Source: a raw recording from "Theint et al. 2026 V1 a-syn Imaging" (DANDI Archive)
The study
Thy1-jRGECO1a mice were injected in primary visual cortex (V1) with alpha-synuclein pre-formed fibrils, which seed aggregates, or a control solution, then imaged awake through a cranial window over the following months. The study asks how cortical alpha-synuclein pathology affects spontaneous and visually evoked activity.

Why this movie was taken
It is one of many recordings in the collection, not chosen for its content, and may be uneventful. Mouse 458, awake and head-fixed, 3 months after injection; fibrils or control is not stated. Two-photon imaging of upper-layer V1. jRGECO1a brightens in neurons and their processes when they fire; it does not report aggregates. Left: fluorescence, fixed contrast. Right: dF/F in the same field, against each pixel's 30th percentile, 0% (black) to +76% (white); faint flickering grain is photon noise. By protocol, gratings in one of 8 directions are shown to the opposite eye for 1 s, then 3 s of gray screen; onsets and directions are not in the file. 150 frames, 0-59.6 s, each averaging 4 raw frames (10 Hz), so 0.4 s apart; excerpt of raw frames 548-1147 of 1500. Pixels 1.1 µm. Frames rigidly aligned and smoothed; motion in depth and bleaching uncorrected; orientation may be rotated or mirrored.

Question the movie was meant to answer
How does activity of V1 neurons vary across cells and over time while drifting gratings are shown?

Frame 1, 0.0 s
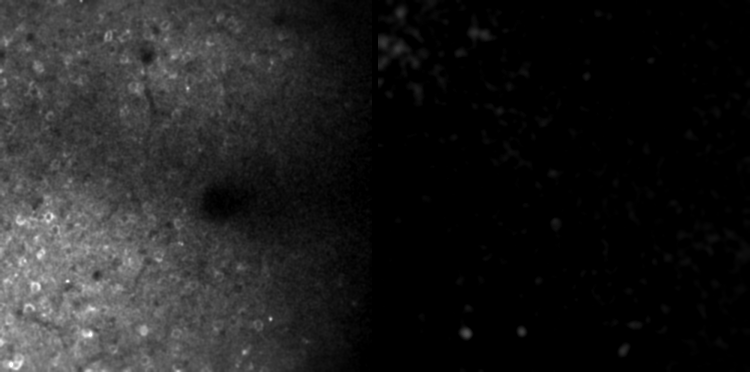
These are upper-layer neurons of mouse V1, mostly excitatory because the Thy1 promoter drives jRGECO1a chiefly in pyramidal cells. Many somata appear as rings, since the indicator fills the cytoplasm and is largely excluded from the nucleus, and the haze between them is neuropil, the mesh of dendrites and axons. Dark spots and thin dark lines are probably blood vessels, which lack indicator and absorb light; the largest dark patch may be a vessel shadow, and the tissue beyond it is too dim to judge activity well.

When a neuron spikes, calcium enters through voltage-gated channels and binds jRGECO1a, which brightens quickly. In V1 of Thy1-jRGECO1a mice it falls by half about 110-180 ms after the last response peak (PMC6181368), so a brief burst can be mostly gone one or two frames later. In mouse V1, individual neurons prefer particular grating directions, with neighbours mixed in preference, so each stimulus should recruit a sparse, scattered subset, modulated by arousal and running. The study asks whether seeded alpha-synuclein pathology alters this.

Right now the population is mostly quiet. Only a few separated somata stand modestly above baseline, with a weak, diffuse rise in one neuropil-rich corner far from them. Bright resting rings do not mean active cells: most show no dF/F. This could be gray screen or a weakly driving grating.

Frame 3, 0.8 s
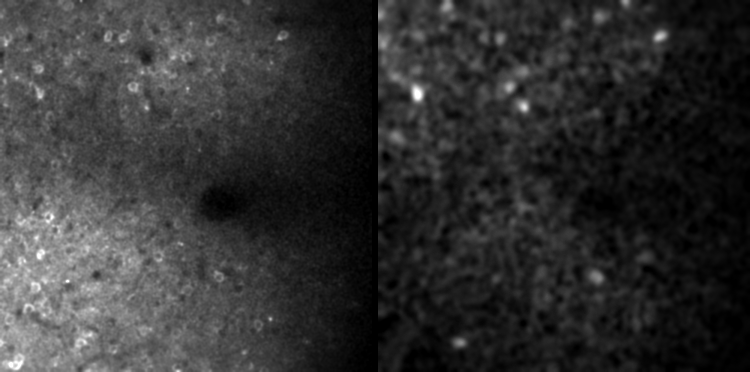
The local network shifts from near silence to broad activation: a handful of scattered neurons respond strongly while the neuropil between them rises more weakly across much of the field. One soma leads, already raised at 0.4 s and much brighter at 0.8 s, as expected if continued spiking adds calcium faster than the cell clears it. Several others stand out only at 0.8 s, some beside neighbours that barely change. The three cells active at the start have faded, so a different subset is now engaged.

Grating onset could explain this, with tuned neurons firing above shared input to dendrites and axons, but so could arousal or the start of running. A change of focal plane is an unlikely cause: the vessels and the rings of inactive cells stay as sharp as before, and the rings that changed are those of cells that brightened. Even so, the leading cell's stepwise rise in one place is the most convincing calcium response.

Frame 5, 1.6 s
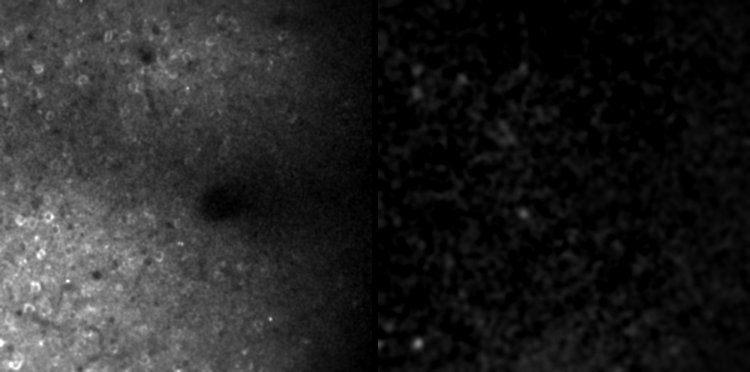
The broad activation collapses within about 0.8 s, and its cells do not fade together. The leading soma is already dimming at 1.2 s, while a close neighbour, barely raised before, brightens to nearly match it. Most of the other strongly active cells have dropped sharply by then. Neighbouring neurons therefore peak at different times, as expected if each follows its own tuning and inputs. By 1.6 s this pair retains only a weak signal, as expected from the fast decay of jRGECO1a once spiking stops. One separate soma low in the field is now modestly active.

The neuropil stays raised at 1.2 s, then falls to near baseline across the field in one 0.4 s step. A roughly 1 s episode could fit a grating or a brief arousal change. At 1.2 and 1.6 s the tissue with almost no indicator also brightens, by about the same absolute amount at every depth of shadow. This is added light rather than calcium, probably from the stimulus screen, so it may mark a moment in the grating cycle.

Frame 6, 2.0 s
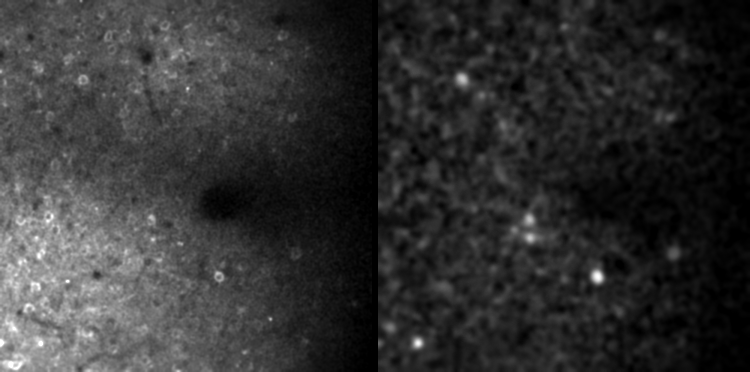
A second wave of activity recruits a largely different set of neurons. The strongest responder was near baseline at 1.6 s; its faint resting ring is now bright around a dark nucleus, as expected when calcium rises in the cytoplasm. Two somata close together and one in the upper field also light up, and the soma modestly active low in the field, in bright neuropil, strengthens. The pair that led the first episode has faded to near baseline, so these cells are probably driven by different inputs or tuning.

The neuropil rises weakly again across much of the field, about 1.2 s after its earlier peak. With gratings 4 s apart, both rises cannot be grating onsets. The added light of 1.2-1.6 s has gone by now, so if it came from the screen, this wave follows a change on the screen and could include responses to a grating ending; spontaneous activity or arousal remain possible. Vessels and inactive rings keep their sharpness, so a depth shift is not needed to explain it.

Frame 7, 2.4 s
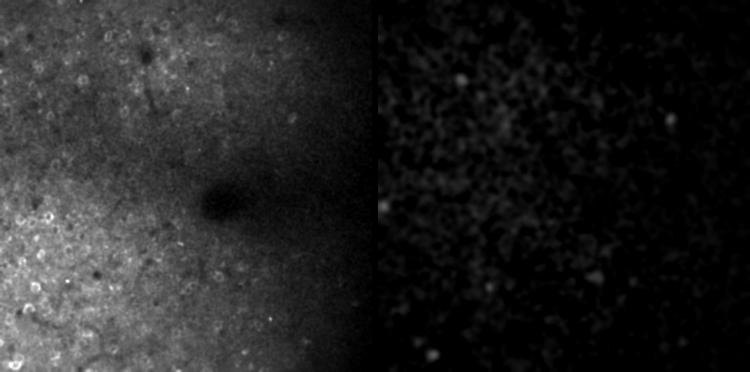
The second wave ends within one 0.4 s step. The strongest soma falls from a bright ring to a faint one with a small residual signal, the close pair drops to baseline, and the neuropil sinks across the field to near baseline. Reduced spiking followed by calcium clearance is enough to explain this: in Thy1-jRGECO1a mice the signal halves in roughly 110-180 ms (PMC6181368), so a brief burst early in the previous frame would be largely cleared by now. The vessels and inactive rings look the same before and after, which gives no sign that the cells moved out of the imaging plane.

A few somata stay modestly raised, including one in the upper field that has dimmed only partly and one near the dim tissue that has strengthened slightly. Their different rates of fading show that spiking stopped at different times in different cells, even as the shared input ended.

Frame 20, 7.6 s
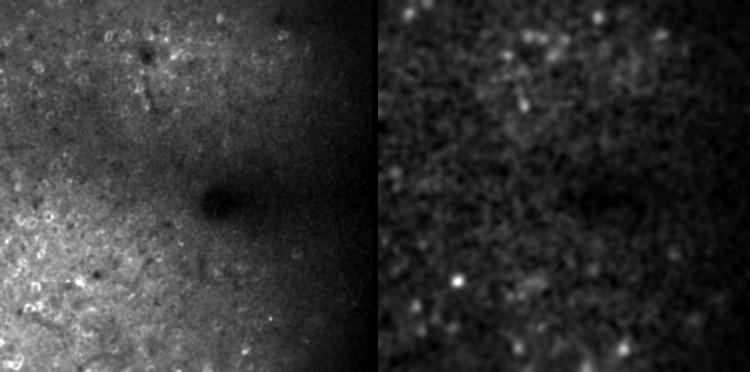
Shared rises alternate with turns taken by individual neurons, and some of them begin to repeat at about 4 s. By 3.2 s the neuropil is raised across most of the field and one soma low in the field is very bright; it stays bright at 4.0 s and has faded by 4.8 s. As it fades, a nearby soma, one of those raised at 0.0 s, strengthens.

The neuropil rises again at 5.2 s, led by the same upper soma that led at 0.8 s, and tissue with almost no indicator brightens at 5.6 s as it did at 1.2-1.6 s. At 6.0 s the upper-field cell active at 2.0 s is strongly active again, exactly 4 s later. Return of the added light and of these cells together suggests that the light comes from the screen and that the cells follow the grating cycle.

The population is nearly silent at 6.4-6.8 s. At 7.6 s many scattered somata and the neuropil rise together, led by an isolated soma in the lower neuropil, about 4 s after the 3.2-4.0 s rise but without a step of added light. This may be a second phase of the stimulus response, or spontaneous activity. The bright spot beside the vessel stays in one place while the vessel remains sharp, so it is probably a soma or process rather than movement.

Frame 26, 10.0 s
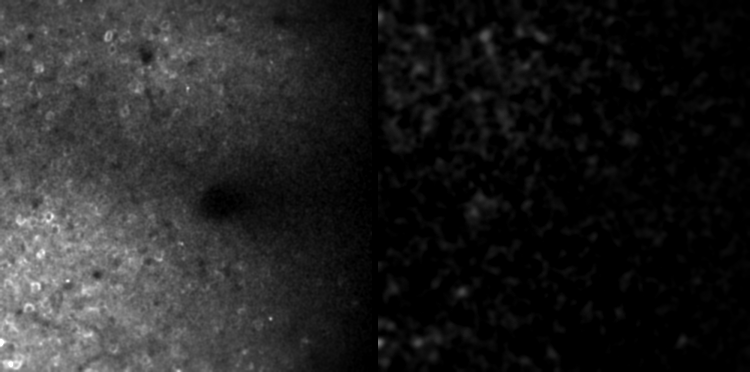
The broad rise gives way to cell-specific activity, then near silence. The neuropil is still raised at 8.0 s, when an upper-field soma that was near baseline at 7.6 s becomes the strongest responder. This cell stays active at 8.4 s as the neuropil sinks, brightens again at 8.8 s and is near baseline by 9.6 s. Because jRGECO1a halves within about 0.2 s in these mice, a signal lasting over 1 s needs repeated spiking.

At 8.8 s the neuropil around this cell rises with several neighbouring somata, while the lower neuropil stays dim, so the input is probably local. A separate soma near the dim tissue brightens as a ring; by 9.2 s a close neighbour joins it and the lower neuropil rises too.

The lower soma strong at 7.6 and 8.0 s vanishes by 8.4 s, a loss that fits an abrupt end of its spiking. Tissue with almost no indicator brightens again at 9.6 s, 4 s after the last such step, so the neuropil rises of 8.8-9.2 s sit at the same point in the cycle as those near 0.8-1.2 and 5.2 s. The quiet at 10.0 s probably falls in gray screen.

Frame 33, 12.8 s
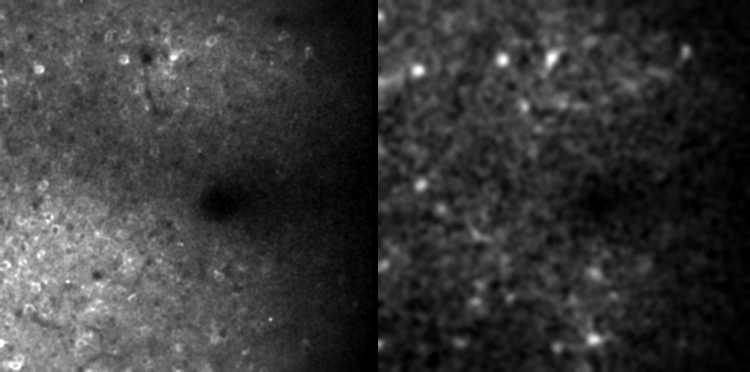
The population produces two brief episodes with largely different participants, separated by near-complete quiet. At 10.8 s scattered neurons light up over weakly raised neuropil, led by a soma near the bottom edge and by one just below the large dark patch, which also led at 2.0 s. By 11.2 s the neuropil has dropped, but the second soma keeps a small signal, compatible with calcium clearance after spiking.

At 11.6-12.0 s nearly the whole field sits about 12% below its usual level, with the vessels and rings still sharp, so reduced shared input is a better explanation than movement. The neuropil then rises by 12.4 s, ahead of strong soma signals. At 12.8 s three upper-field somata dominate; two were faintly raised at 12.4 s, which favours building calcium. More neurons are active now than at almost any earlier moment.

This rise comes 12 s after the one at 0.8 s, three cycles of the 4 s protocol, with earlier rises at 5.2 and 8.8-9.2 s in between. It therefore fits a response to the grating cycle, although its unusual strength may also owe something to arousal.

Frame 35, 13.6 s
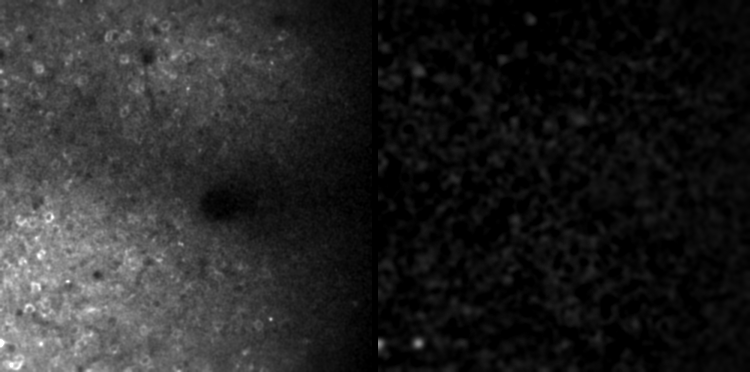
The shared episode breaks up cell by cell, then ends abruptly. At 13.2 s the neuropil is still raised, but the three leading upper-field somata have diverged: the middle one stays bright while its two companions dim. Another soma near the dim tissue and one beside the fading bottom-edge cell brighten as new rings. Such differences under a common background suggest separate spiking histories, with the middle neuron probably firing longest.

By 13.6 s the neuropil has dropped to near baseline almost everywhere, and the middle soma has lost nearly all its dF/F in 0.4 s, though its resting ring remains. With a half-decay under 0.2 s in these mice, an abrupt end of spiking is enough to explain this, and the surrounding structure does not change.

Tissue with almost no indicator brightens at 13.2-13.6 s, once more 4 s after the previous step. As this happens, a soma low in the field becomes bright against the quiet neuropil. It is the same cell that rose at 1.6-2.0 s, at the same point in the cycle, so it is a good candidate for a stimulus-locked response.

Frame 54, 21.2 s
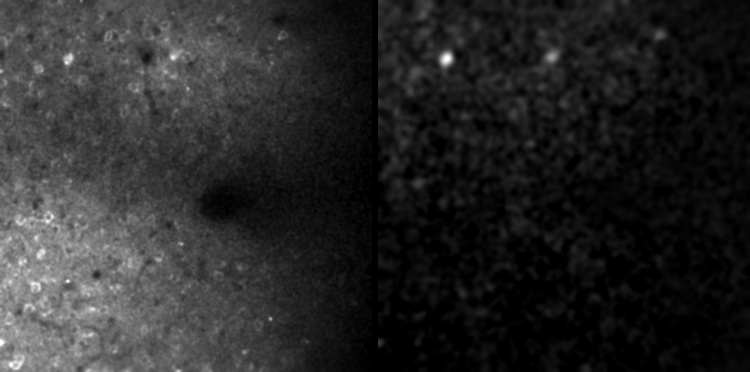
Several shared rises come and go, with single neurons firing between them. At 14.0-14.4 s the upper soma that fired at 2.0 and 6.0 s is very bright, again 2 s into a 4 s cycle, and it is fading at 14.8 s as the neuropil subsides. The neuropil rises at 15.2-15.6 s, drops to about 12% below its usual level for the single frame at 16.0 s, and rises again at 16.4-17.2 s. Such a brief dip cannot be bleaching; it is probably a momentary loss of shared input. A soma near the top, toward the dim tissue, is strong at 15.6 s and still stands out at 16.0 s.

The low soma of 13.6 s returns at 17.6 s, 4 s later and just as indicator-poor tissue brightens again, which supports stimulus locking. The soma toward the dim tissue fires again at 18.8 s and weakly at 20.0 and 21.2 s, over an otherwise sparse population.

At 21.2 s a previously quiet upper soma becomes by far the strongest responder, with a weaker cell beside the vessel and raised upper neuropil, while lower neuropil stays quiet. The next step of added light begins now, so this may be a response to another grating that recruits other cells.

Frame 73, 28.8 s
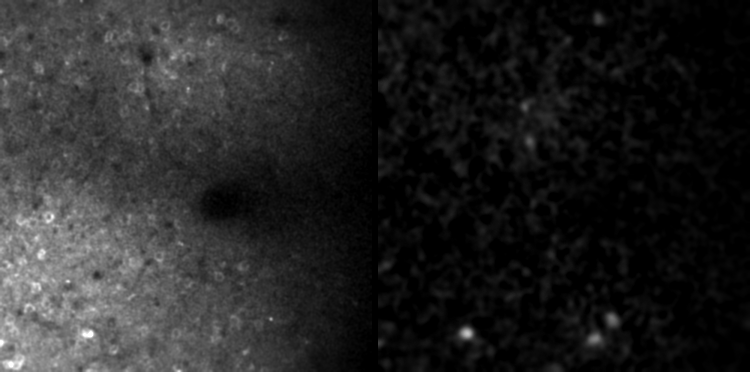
A sparse, changing population builds into a broad episode, then quiets before a few lower-field neurons respond alone. At 22.0 s the upper soma that fired at 2.0, 6.0 and 14.0 s is very bright over quiet neuropil, keeping its place in the 4 s cycle but skipping some cycles, as a direction-tuned or variable responder would. By 22.4-22.8 s nearly everything is silent.

From 23.2 s scattered somata brighten, and at 24.8-25.2 s the neuropil rises across the field and many neurons join, including a tight group on the side away from the dim tissue. This peak coincides with the next step of added light in indicator-poor tissue at 25.2-25.6 s, so it fits a grating response.

The cell beside the vessel returns at 23.2 s, stays active through 25.2 s and is strongest at 26.4 s, when an adjoining neuron joins it and the tight group has faded. Its return in one place favours repeated spiking.

Upper neuropil rises alone at 28.0 s. At 28.8 s a low soma already active at 23.6-25.2 s is strong again, alongside a new pair, over quiet neuropil. It also fired at 0.0 and 4.0-4.8 s, so it recurs often, but not at one fixed point in the cycle.

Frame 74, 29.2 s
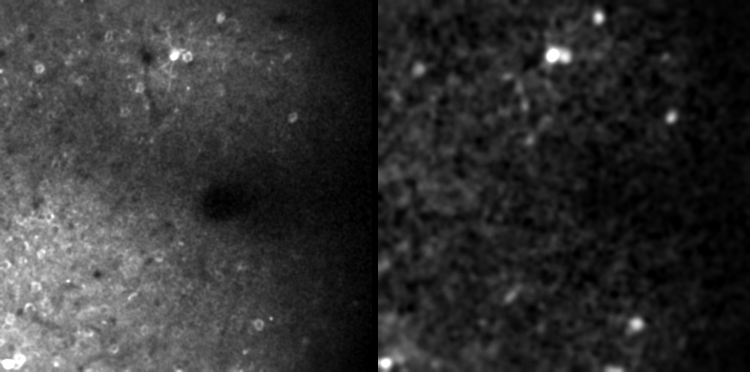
Activity switches to a largely different set of neurons within one 0.4 s step. Two adjoining upper-field somata, near baseline at 28.8 s, are now the strongest responders; one, the cell beside the vessel that fired at 23-26 s, looks filled, its neighbour keeps a dark nucleus, and fine dendrite-like processes are visible beneath them. Other isolated somata brighten near the top edge, beside the dim tissue and low in the field, and a cluster at the lower corner becomes very bright, while the neuropil rises more weakly across the field. Such sparse recruitment fits a burst of spiking in cells with shared drive, perhaps a grating preference: the rise comes 4 s after the peak at 25.2 s.

The low soma and pair active at 28.8 s are now near baseline. If they stopped spiking early in that frame, the fast decay of jRGECO1a in these mice explains the loss. The vessels and inactive rings are as sharp as before, so the gains and losses are probably real changes in firing. The filled neuron saturates the scale, so the size of its response is uncertain.

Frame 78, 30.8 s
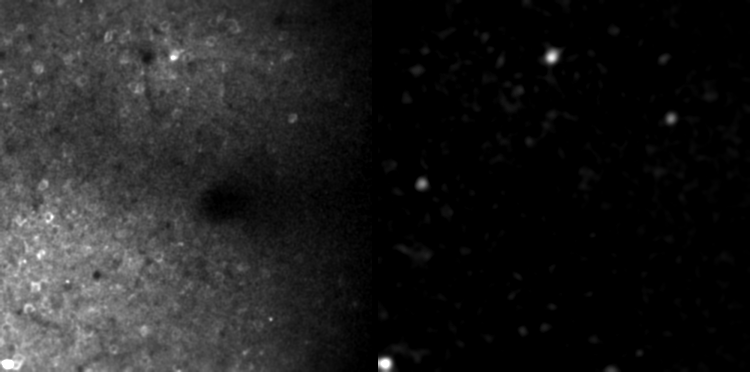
The shared activity fades, leaving a few neurons active against a nearly silent field. At 29.6 s the lower neuropil reaches its peak and indicator-poor tissue shows the next step of added light, while the upper-field pair drops sharply, the low soma vanishes and a soma on the side away from the dim tissue brightens in their place. At 30.0 s the neuropil falls across the upper field and these cells dim together. By 30.4 s the filled upper cell, the new soma and the one beside the dim tissue are all bright again. All three outlast the neuropil, which sinks to baseline by 30.8 s, and the lower-corner cluster stays very bright throughout.

A joint dip and return suggests shared input with two bouts of spiking, and lasting signal needs continued firing. A ring appears below the large dark patch at 30.0 s, but it is the cell that led at 2.0 and 10.8 s, so it is more likely firing than moving into focus. The filled upper cell returns while its adjoining neighbour stays near baseline, so these two can fire separately as well as together.

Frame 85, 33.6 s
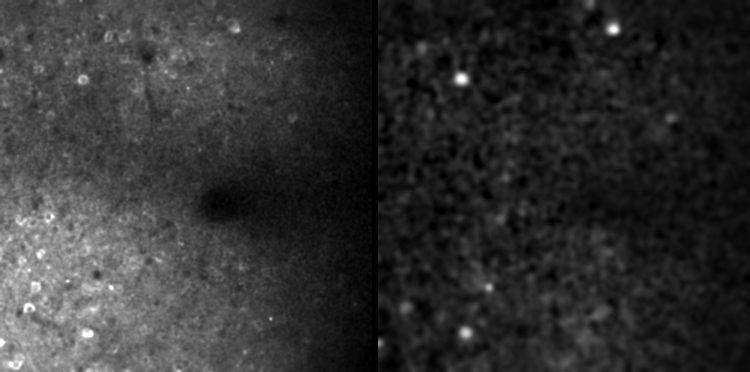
Firing becomes concentrated in a few independently timed neurons, one of them active for more than 2 s. A soma near the bottom edge, the same cell that fired at 28.8 s, is modestly raised at 31.2 s, stronger at 32.0 s, weak at 32.4 s, very bright at 32.8 and 33.2 s, and falling by 33.6 s. As jRGECO1a clears within a frame or two in these mice, this time course implies several bouts of spiking.

Other cells behave more briefly. A mid-field soma flares at 31.2 s and is nearly back to baseline by 31.6 s, as expected after a short burst. The lower-corner cluster fades over two steps as the bottom-edge cell starts.

The neuropil rises at 31.2, 32.0 and 33.6 s without matching the bottom-edge cell. The rise at 33.2-33.6 s comes with the strongest step of added light in indicator-poor tissue so far, 4 s after the last. At 33.6 s a top-edge soma active since 32.8 s is joined by a very bright upper ring, the cell that fired at 2.0, 6.0, 14.0 and 22.0 s. It is again close to its usual point in the 4 s cycle, so this recruitment is probably stimulus-locked.

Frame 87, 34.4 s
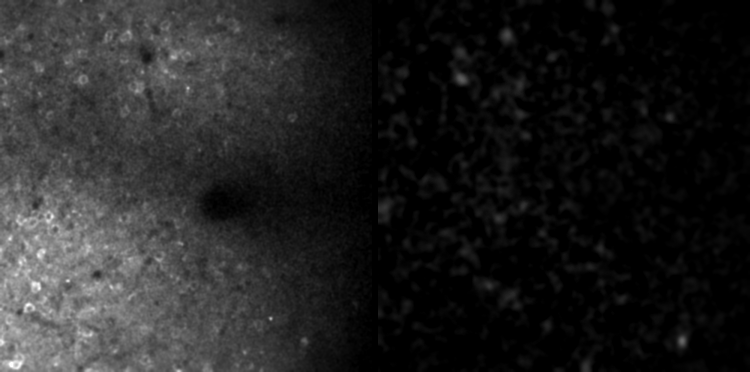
The last active neurons fall silent one after another, then the whole field quiets. The bottom-edge soma, still bright at 33.6 s, reaches baseline by 34.0 s, as expected once its spiking stops. The top-edge soma dims in the same step, while the upper-field ring that joined at 33.6 s stays near-maximal, so its firing continued longer. The low soma that rose at 2.0, 14.0 and 17.6 s is active again at 34.0 s, also at its usual point in the 4 s cycle. A low compact spot shows a fine process running from it at 34.0 s, perhaps a dendrite. Two mid-field spots brighten only briefly.

By 34.4 s nearly all of this has gone and the neuropil is back near baseline. The indicator-poor tissue dims at the same time because the added light of 33.2-33.6 s has ended, while the neuropil drop itself fits the end of a stimulus response. The upper ring keeps only weak dF/F, a fall that rapid clearance can explain. One soma low and toward the dim tissue is newly raised in this single frame, so it is only tentatively a response.

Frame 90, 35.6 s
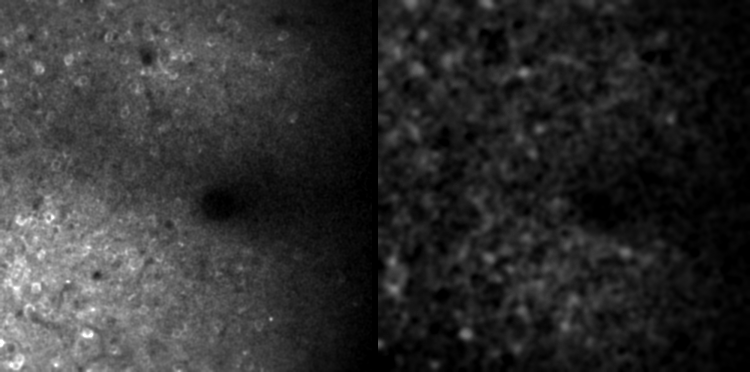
The network moves from near silence to a broad, weak rise shared mainly by the neuropil, with no strongly dominant soma. The recovery is not smooth: at 34.8 s the upper neuropil rises slightly and an elongated signal, perhaps a soma with its process, flares on the side away from the dim tissue. It is much weaker by 35.2 s, when most of the lower field is still at or below baseline. By 35.6 s the neuropil is raised across upper and lower fields together, which could reflect synaptic input to dendrites and axons that drives few cells to fire strongly.

One low soma, the bottom-edge cell of 31-33 s, brightens at 35.2 s, before the lower neuropil, and remains raised at 35.6 s, so it is the better candidate for cell-specific firing. Indicator-poor tissue shows no step of added light now, and the vessels and inactive rings keep their sharpness, so the diffuse rise is probably calcium. It comes about 2 s after the last light step, as the rises near 3.2-4.0, 7.6 and 15.6 s did, and may be a second phase of activity within the cycle. The soma raised at 34.4 s did not persist, leaving that response unsupported.

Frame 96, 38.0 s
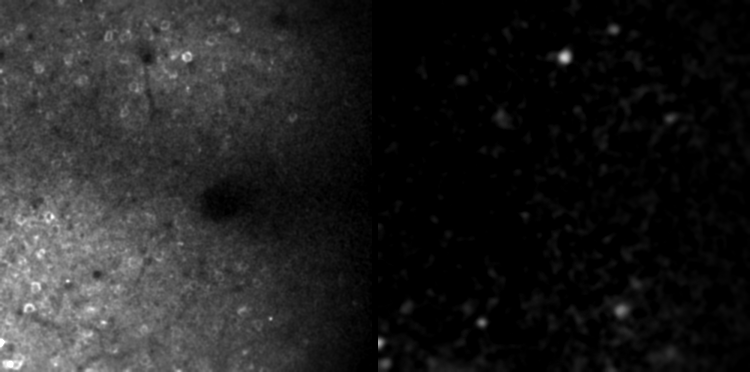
The network passes from weak shared input to strong, staggered firing in many neurons. With the neuropil still raised at 36.0 s, the low soma of 35.6 s becomes very bright and stays so at 36.4 s. At 36.8 s an adjoining soma about 12 µm away takes over; it was already seen alone at 29.6-30.4 s, so it is a separate neuron rather than a shift of the plane. An upper soma on the side away from the dim tissue is near-maximal at 36.0 and 36.4 s, then fades over about 1 s, more slowly than jRGECO1a clears in these mice, so its spiking probably tapered off.

Two adjoining upper-field somata switch on together by 36.8 s, one filled and one ringed, the pair from 29.2 s. Repeated joint onset in place suggests some shared drive. Their timing then diverges: the filled cell is nearly lost by 37.6 s, while the ringed one stays near-maximal and dims at 38.0 s.

At 37.2-37.6 s indicator-poor tissue shows the next step of added light, 4 s after the last. By 38.0 s the light and most neuropil signal have gone, which fits the end of a stimulus response.

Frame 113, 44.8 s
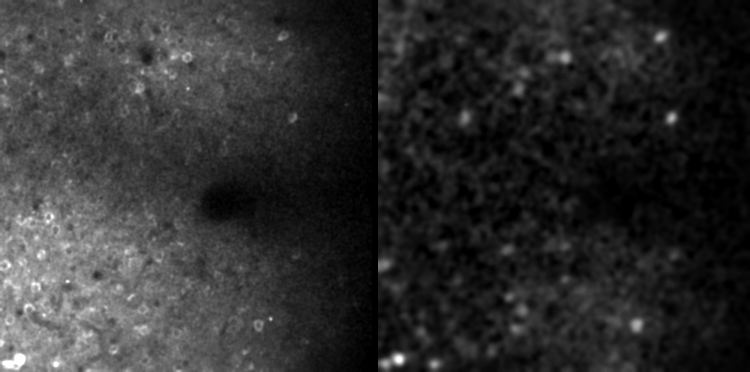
The network alternates between near silence and broad, weak activation, while a few neurons fire repeatedly. At 38.8 s the filled cell of the upper pair is bright again with its ringed partner weaker, and at 39.2 s the filled cell is nearly alone. Both are active at 44.0 s, and by 44.8 s the ringed cell is the stronger. The two therefore share some onsets but can fire separately.

Almost nothing is active at 40.4 s. At 41.2-41.6 s the neuropil rises across the field, together with the next step of added light in indicator-poor tissue, and two adjoining somata near the bottom edge brighten. One stays near-maximal at 42.0 s and active at 42.4 s after the neuropil has fallen, which needs continued spiking.

At 42.8-43.6 s the field falls to its lowest level of the recording so far, up to 15% below usual, with structure still sharp, so shared input was probably very low. Neuropil and scattered somata rise together at 44.4-44.8 s, close to the time expected for the next grating. The soma beside the dim tissue, strong at 39.2 s, returns in place, favouring repeated firing.

